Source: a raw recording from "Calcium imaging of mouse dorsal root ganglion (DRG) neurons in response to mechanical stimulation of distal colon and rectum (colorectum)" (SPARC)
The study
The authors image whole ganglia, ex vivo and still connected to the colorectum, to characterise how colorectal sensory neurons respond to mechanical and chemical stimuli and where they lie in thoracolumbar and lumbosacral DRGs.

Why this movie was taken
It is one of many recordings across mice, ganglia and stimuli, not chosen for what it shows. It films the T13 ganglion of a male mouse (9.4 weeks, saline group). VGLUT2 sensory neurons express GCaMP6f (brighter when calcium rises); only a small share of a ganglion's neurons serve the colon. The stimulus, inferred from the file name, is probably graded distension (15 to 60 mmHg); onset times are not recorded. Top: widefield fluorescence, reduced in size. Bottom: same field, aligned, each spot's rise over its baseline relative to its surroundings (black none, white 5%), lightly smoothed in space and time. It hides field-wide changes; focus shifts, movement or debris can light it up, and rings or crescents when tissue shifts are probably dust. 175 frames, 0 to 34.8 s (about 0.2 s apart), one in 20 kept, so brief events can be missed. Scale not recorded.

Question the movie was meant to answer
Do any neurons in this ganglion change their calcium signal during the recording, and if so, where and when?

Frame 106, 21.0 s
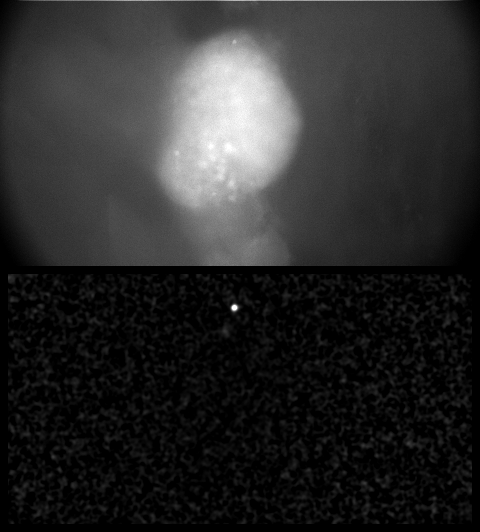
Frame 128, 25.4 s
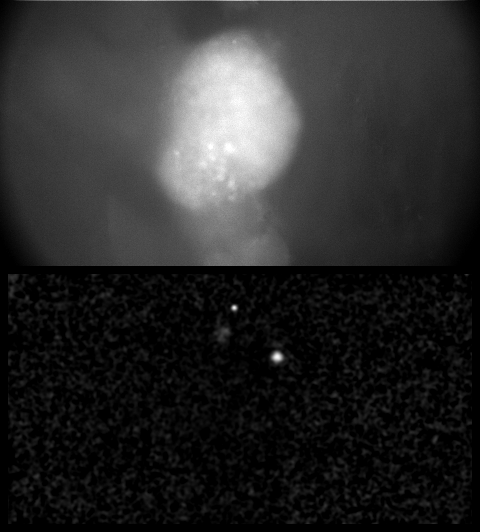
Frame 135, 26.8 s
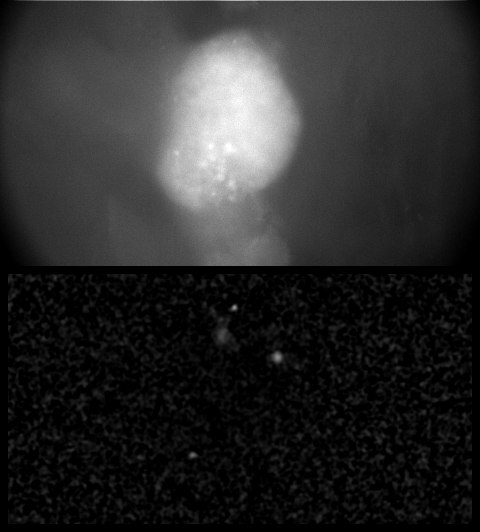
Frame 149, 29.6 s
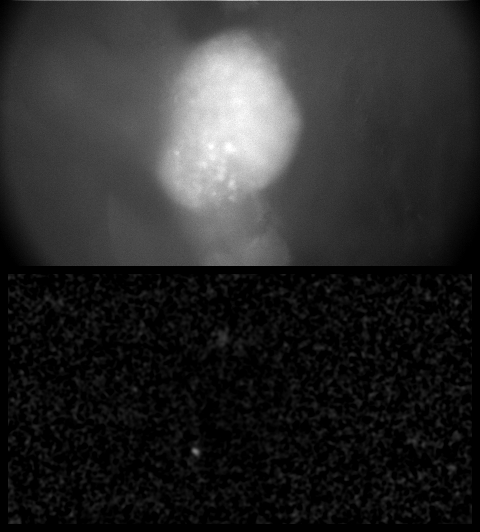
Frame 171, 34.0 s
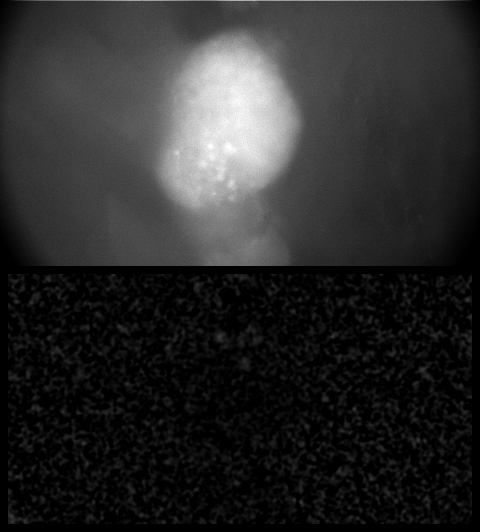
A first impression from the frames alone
A deep flank neuron fires once, at a time that repeats in another distension recording. Frames: the spot is at most a hint at 23.8 s, clear by 24.8 s, strongest at 25.4 to 25.8 s, and fades in place by about 28.6 s. The notes report the same position rising near 24 s in a distension recording at another focal depth, but not in a shear-flow recording. Inference: a short spike train timed by a pressure step, probably in a higher-threshold or rapidly adapting colorectal afferent. It is the only cell here with outside evidence for stimulus locking, but two repeats could coincide by chance.

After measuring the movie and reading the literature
Neuron's brief flash repeats, but starts too early
One nerve cell in a mouse ganglion brightened once, at nearly the same moment in two separate gut-stretching recordings, but it began just before the small tissue jump that may mark the third stretch, stayed dark around the other jumps, and also lit up late in a flow recording, so a link to gut pressure is not shown.

What could not be tested comes first: there is no pressure log, no unstimulated recording, and only one other distension recording of this field. Two tests that could be run, onset order and the other cycles, came out against a simple pressure response.

The spot itself is a real cell event. In the raw panel a round spot on the flank of the T13 ganglion brightens from 24.4 s, peaks near 6% at 25.4 s and is gone by about 28 s, 14.7 times the noise. It stays in place, is unsaturated and survives motion correction. It behaves like a sensory neuron's calcium transient.

Its timing repeats in 2 of 2 same-field distension recordings: in lyr1_1 the cell rises from 24.2 s and peaks at 26.0 s. Zero lag is the best of 175 shifts. That is weaker than it sounds. Only 1 of 3 co-active cells matches, and mismatched cells reach the same score in 3 of 113 pairs, so chance is roughly 8% across three cells. The two files are probably separate runs, since small movements that are reliable within each movie do not match between them.

The tissue keeps a clock. In both recordings the ganglion jumps sideways at 7.8, 16.4, 24.8 and 33.4 s and returns after about 2.2 s. In another mouse's distension recording the four jumps grow with each cycle. In lyr1_1 growth stops at the fourth jump, and in lyr1_2 the jumps are faint and of opposite sign. I infer that they mark pressure steps; which phase is the distended one is not settled.

Against that clock the first reader's explanation weakens. Calcium is already up before the third jump in 2 of 2 runs, above all 114 baseline windows in each, with three sizes of measuring circle. The onset was measured in the panel without time smoothing. The cell rises around 1 of 4 jumps. The first 1.4 s after the fourth is flat, where the third gave about 5%. A high-threshold afferent, as this laboratory defines it, responds at 30, 45 and 60 mmHg; a rapidly adapting one should answer other steps too. Neither label is supported, though a lagging jump and the short fourth window leave room.

The claimed control fails. In the same-field shear recording this cell climbs to about 3% in the last two seconds, so it can be active without distension. The lyr1_2 files could not be matched to this field.

My reading: one neuron, one transient in each of two runs, somewhat more likely linked to the protocol than coincidental (about 55 to 40), cause untested. Distension-responsive T13 colorectal afferents are already published (PMC7991386), so interest is low.

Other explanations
1. Spontaneous or ongoing activity coinciding by chance, about 40%. For: activity without distension late in shear; other cells fire with no shared timing; about 8% chance rate after the mismatched-pair control; the cell was picked because it looked matched; about 10% of L4 neurons were spontaneously active in control mice in vivo (PMC11017743). Against: best match at exactly zero lag in the only repeat.
2. High-threshold response to the third (45 mmHg?) step, about 15% (inside the 55%). For: overlap with cycle 3 in 2 of 2 runs. Against: onset precedes the jump in 2 of 2; no response in the first 1.4 s of the fourth. It needs the jump to lag pressure and the fourth response to be delayed.
3. Rapidly adapting response, below 10% (overlaps 2). Against: silent at 3 of 4 jumps; the fitted decay of 1.2 to 1.4 s resembles the indicator's own.
4. Something else locked to the protocol (slow filling, a contraction, release), about 35% (inside the 55%). Jump polarity is unresolved: 2.2 s pulses, or about 6.2 s distensions with 2.2 s gaps. The short reading is preferred because no clear start near 1.6 s is seen; in the long reading the cell fires just before and during release. None of these was tested.
5. Motion, focus, dust, display or averaging artefact, about 2%: the event is in the unsmoothed top panel, and jumps of similar size do not light it. The lower panel's time smoothing cannot make the early onset, which was measured in the top panel, where the jump is sharp. Keeping 1 frame in 20 can hide brief events but cannot advance an onset by two or more frames.
6. One run filmed by two cameras, about 3%.

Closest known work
Nearest: PMC7991386 (opened): same preparation, T13 included, distension-evoked GCaMP6f transients. It differs in that its high-threshold class responds at every step from 30 mmHg, whereas this cell rose around 1 of 4 jumps. PMC6513768 (opened in part): same laboratory, lumbosacral ganglia, 791 afferents, transients back to baseline in 1 to 2 s; no T13 recordings and no single-step cell in the passages read. PMC11017743 (opened in part): spontaneous activity in about 10% of L4 neurons of control mice in vivo; other ganglion and preparation. Left as new: only this cell's timing in two files and the jump clock, neither of which establishes new biology.

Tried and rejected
Simultaneous two-plane capture as the cause of the repeat. Motion artefact. Matching lyr1_2 to this field by flips and rotation in 3-degree steps (no match). An early event near 3.8 s in the shear file: no compact spot in the difference map, so not claimed. The 0.94 as a raw number: mismatched pairs reach 0.90 and 0.72. The nominal p 0.006 at face value: it also appears in 2 of 14 main-shear comparisons of the same position, both positions quiet in main, and in 3 of 113 mismatched active pairs. Jump-locked responses across all active cells: no other cell shows the same pattern in both runs.

